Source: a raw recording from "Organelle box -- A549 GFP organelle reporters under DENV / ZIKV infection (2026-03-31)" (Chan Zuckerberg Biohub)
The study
Live A549 human lung adenocarcinoma cells, each well carrying one GFP-tagged organelle marker, are imaged in 3D every 6 h on a spinning-disk confocal, in two uninfected wells, a dengue virus well and a Zika virus well.

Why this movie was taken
It is one of 9 fields from the dengue well (C3) with this marker, part of a systematic collection for comparing organelles across conditions; it was not chosen for what it shows. Left: GFP-EEA1, a marker for early endosomes, as a maximum projection that may not span the cells' whole depth (gamma 0.7, fixed contrast, brightest parts can saturate). Right: label-free phase, one plane, reconstructed from brightfield. No channel reports which cells are infected. 4 frames, at 0, 6, 12 and 18 h after the first; filming began a few hours after virus was added, exact delay and dose not given. 0.352 µm per pixel. Cells can move, divide or detach unseen between frames. No correction for bleaching, drift or focus. Fields of one well may overlap and are not independent replicates.

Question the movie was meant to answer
Do the number, brightness or distribution of EEA1 spots, or the cells' shape and number, change over 18 h in the dengue virus well, and does any change differ from the uninfected and Zika wells?

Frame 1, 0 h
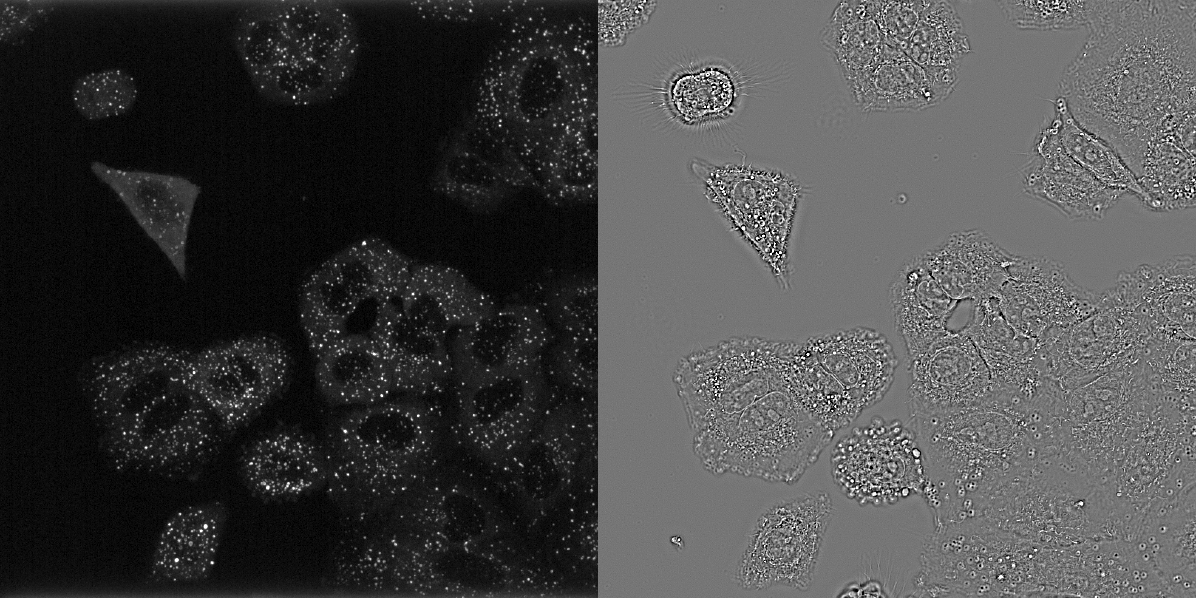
These A549 lung epithelial cells are sorting what they have just internalised through early endosomes. EEA1 is a long tether that cycles between cytosol and membrane: it docks where Rab5-GTP and the lipid PI3P coincide, and helps incoming vesicles fuse. Bright puncta therefore report membrane-bound EEA1, and the haze between them the unbound pool. In other work, dengue virus enters largely by clathrin-mediated endocytosis, passes through Rab5 endosomes, fuses in acidic, usually later compartments and then replicates on ER membranes. Because filming began hours after virus addition, the movie mainly probes how infection affects endosomes after much of the first entry wave.

At this point the endosomal system looks intact. Most cells sit in flat, cohesive islands, with many separate puncta through the cytoplasm, denser around some nuclei, which exclude the marker. Cells already differ: an isolated triangular cell holds much of its EEA1 in a diffuse pool with few distinct puncta, perhaps from higher expression or weaker Rab5/PI3P recruitment. A compact cell with radiating retraction fibres is probably rounding for mitosis, though detachment is possible. A coarsely granular, knobbly cell beside the large island crowds bright endosomes along one side and may be stressed. None of these differences identifies infection.

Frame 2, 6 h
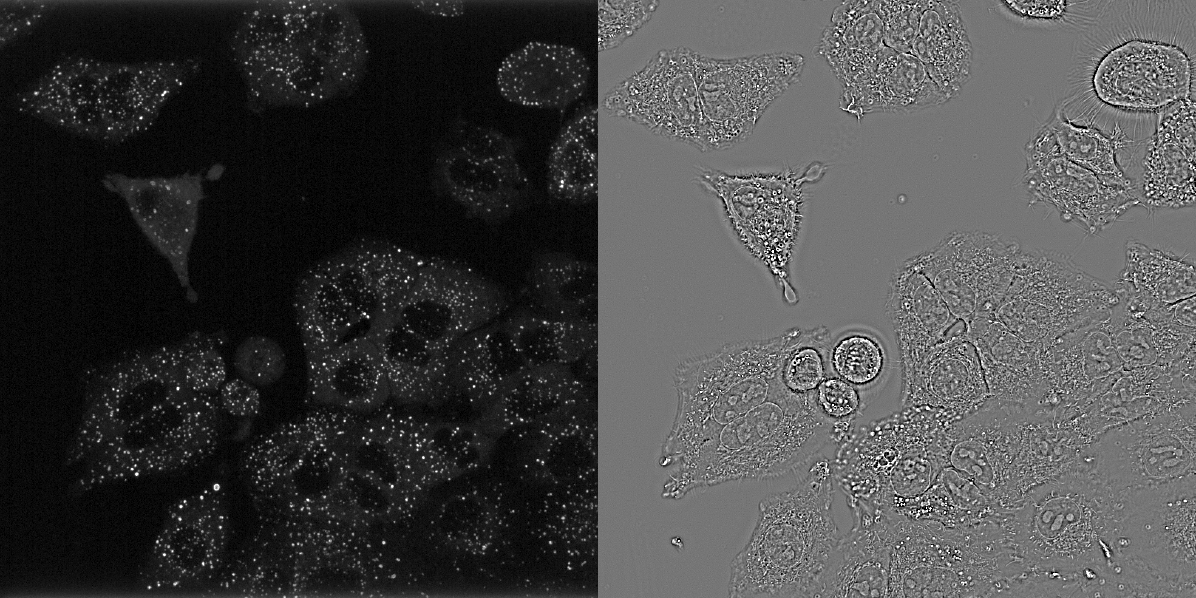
The early endosomal system persists while the cells around it round up, respread and rearrange. A spread, two-cell pair now lies near where the compact cell with retraction fibres was, supporting the mitotic reading: its probable daughters have reattached and both carry abundant EEA1 puncta. A large flat cell at the upper right has now rounded on retraction fibres, with puncta across its body, many at its rim, and no clear nuclear void, as expected if it is entering mitosis.

Three small round cells occupy the edge of the left island where a two-nucleus flat unit sat. Two are small, alike and keep many puncta, and are probably that unit's cells rounded up; its two nuclei were already there, so they need not be new daughters. The third is larger and holds mostly diffuse EEA1 with only a few puncta; mitosis, loosening or arrival from elsewhere are possible. The coarsely granular cell seems to have flattened against the large island, but its margin there is still beaded, so it has respread without losing the knobs. The diffuse triangular cell persists with bulbous tips, perhaps from retraction, and its EEA1 haze has dimmed by about a third while that of other cells held steady, so general bleaching is an unlikely cause.

One EEA1-rimmed ring near the lower cell suggests an enlarged endosome or macropinosome, but a single example is not a dengue effect.

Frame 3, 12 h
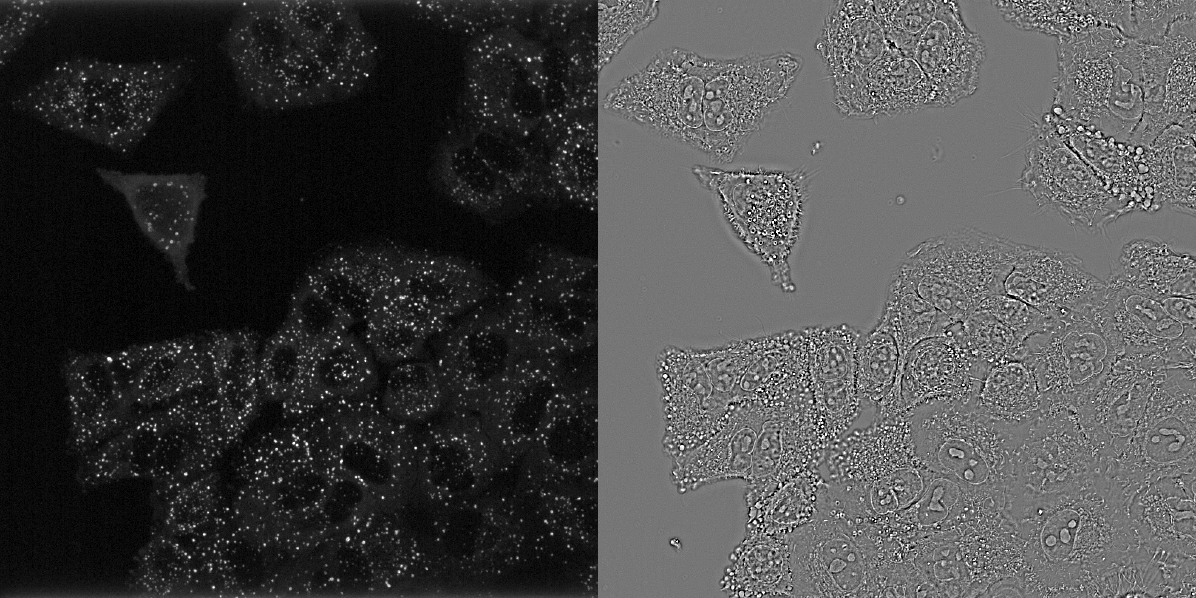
The cells close into a more continuous epithelial sheet while their early endosome network stays largely intact. The left and large islands have met, and the small cell-free hole inside the large island's upper lobe is down to about 20 µm², though not sealed. No small round cells remain at the junction; an elongated unit with two stacked nuclei and many EEA1 puncta now lies where the two punctate round cells were, as expected if they respread together. The diffuse round cell cannot be recognised, and six hours hides its fate. At the upper right, flat cells meeting at a new contact between two nuclei occupy the area of the rounded cell, consistent with mitotic exit and spreading, though no division was seen.

The triangular cell has no more EEA1 puncta than before, but its detectable ones are typically brighter, while its haze is little changed and its bulbous tips have shrunk. Fewer faint and more bright endosomes could mean endosome fusion or more Rab5/PI3P-positive membrane on each; changes in focus or depth are also possible. A compact cell within the large island has many fine puncta and still shows a nuclear void, so crowding explains its shape as well as approaching division does.

Granular, knobbly cells now line one upper-right contact and parts of the joined islands' lower-left edge, possibly through stress or crowding. EEA1 shows no field-wide collapse or clustering that would suggest a shared dengue response.

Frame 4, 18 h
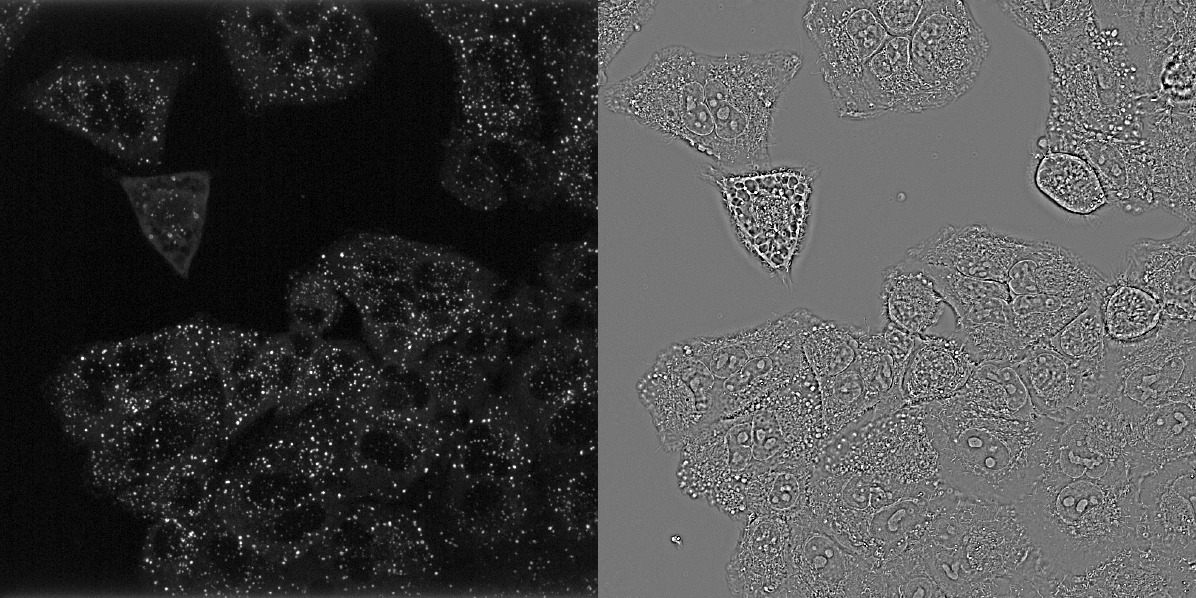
The epithelial sheet keeps its early endosomes while individual cells round up, retract or flatten. At the left side of the upper lobe, a cell has rounded, with fine EEA1 puncta and haze, and the hole beside it has widened about fivefold to roughly 100 µm². This hole sat inside the lobe from the start and had nearly closed, so a retracting cell has reopened an old gap; the join between the two islands holds. Two more cells have rounded farther right, one of them the lower cell of the dim upper-right pair; mitosis or loosening could explain each. A strongly refractile body with no matching EEA1 brightening has also appeared over the sheet near the upper-right border, perhaps a rounded or dying cell. Where the compact cell in the large island sat, flat cells have closely spaced nuclei, possibly daughters, though neighbours may have moved in. The large knobs at the upper-right contact have thinned out, but beads now line the flat cell next to it and the sheet's lower-left margin stays beaded.

The triangular cell changed most: it has withdrawn its tail and filled with vacuoles. Voids in its EEA1 haze suggest that many are not early endosomes, though a few larger EEA1-positive bodies persist. Swollen late compartments, macropinosomes or general stress are possible; because it looked abnormal from the start, dengue cannot be singled out.

Elsewhere, puncta show no consistent shift in position, and their density (about 75 per 1000 µm² of cell-covered area, against 72 at the start) and typical brightness are almost unchanged. Any modest dengue effect needs per-cell counts against the uninfected and Zika wells.

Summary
These A549 cells sort internalised cargo through early endosomes, where Rab5-GTP and PI3P recruit EEA1 from cytosol to membrane. Through 18 h in the dengue well, most cells keep many separate EEA1 puncta while the epithelium around them remodels. At 0 h, cells form separate islands, and a compact cell sits on retraction fibres. By 6 h, a spread pair rich in puncta lies near its place, suggesting division; another cell has rounded at the upper right, and three small round cells sit at the left island's edge. By 12 h, the left and large islands have joined, and flat cells occupy those sites. At 18 h, the sheet remains broad and the join holds, but a small hole present in the upper lobe since 0 h, nearly closed at 12 h, has widened beside a rounding cell, and other cells have rounded too. The isolated triangular cell differs: its EEA1 haze, over three times that of other cells at 0 h, dims by a third by 6 h, its puncta are brighter but not more numerous at 12 h, and its body is vacuole-filled at 18 h. Much other rounding appears reversible or mitotic, though fates between frames are hidden.

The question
In this field, EEA1 spots show no shared change: their density stays at 70–75 per 1000 µm² of cell-covered area, with steady typical brightness and no clustering; modest per-cell changes could still escape. In the other fields checked, density is also nearly flat in one more dengue field (68 to 65), one field from each uninfected well (71 to 74 and 71 to 76) and one Zika field (87 to 88), and rises modestly in a second Zika field (73 to 83). No dengue-specific spot change is therefore evident. Cell shape does change: cells round and respread, and the triangular cell vacuolates. Rounded cells and beaded margins also occur in uninfected wells. Cell cover rises from 61 to 73% here and 61 to 70% in the other dengue field, against about 60 to 81–82% in the two uninfected fields and 60 to 76% in the Zika field of similar starting cover. Slower expansion in the dengue well is a lead only: starting layout and movement also affect cover, cell number was not counted, there is one dengue well, and infection is unmarked.

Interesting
1. The triangular cell's EEA1 haze falls first, its puncta brighten at 12 h without increasing in number, and prominent vacuoles appear by 18 h. Disturbed endosomal maturation could link them, but many vacuoles appear as EEA1 voids. The sequence is clear; the link is speculative, from one cell. Test with LAMP1, a PI3P probe, fluid-phase dextran and dengue NS3 staining, imaged every few minutes.

2. Probable mitotic cells at 0 and 6 h retain EEA1 puncta, and both members of the 6 h pair carry many; a rounded Zika-well cell with a plate-like central band also keeps some. Yet one round cell at 6 h holds mostly haze, and some rounded uninfected cells have only sparse, dim puncta. Clathrin-mediated uptake shuts down in early mitosis (PMC3924242), so endosomes may persist to differing degrees and pass to both daughters. Confidence is moderate because mitosis is inferred. Test with a chromatin marker, faster volumetric imaging and counts per daughter.

3. Knobbly margins persist or shift rather than clear: the granular cell of 0 h flattens by 6 h with a beaded edge, beads line the lower-left margin at 12 and 18 h, and the upper-right knobs give way to beads on the next cell. Long-lived blebbing, contact remodelling or stress could explain this. Uninfected wells have similar cells, so dengue is not needed. Confidence is moderate in persistence, low in cause. Test with membrane and actin markers, a death dye and myosin inhibition.

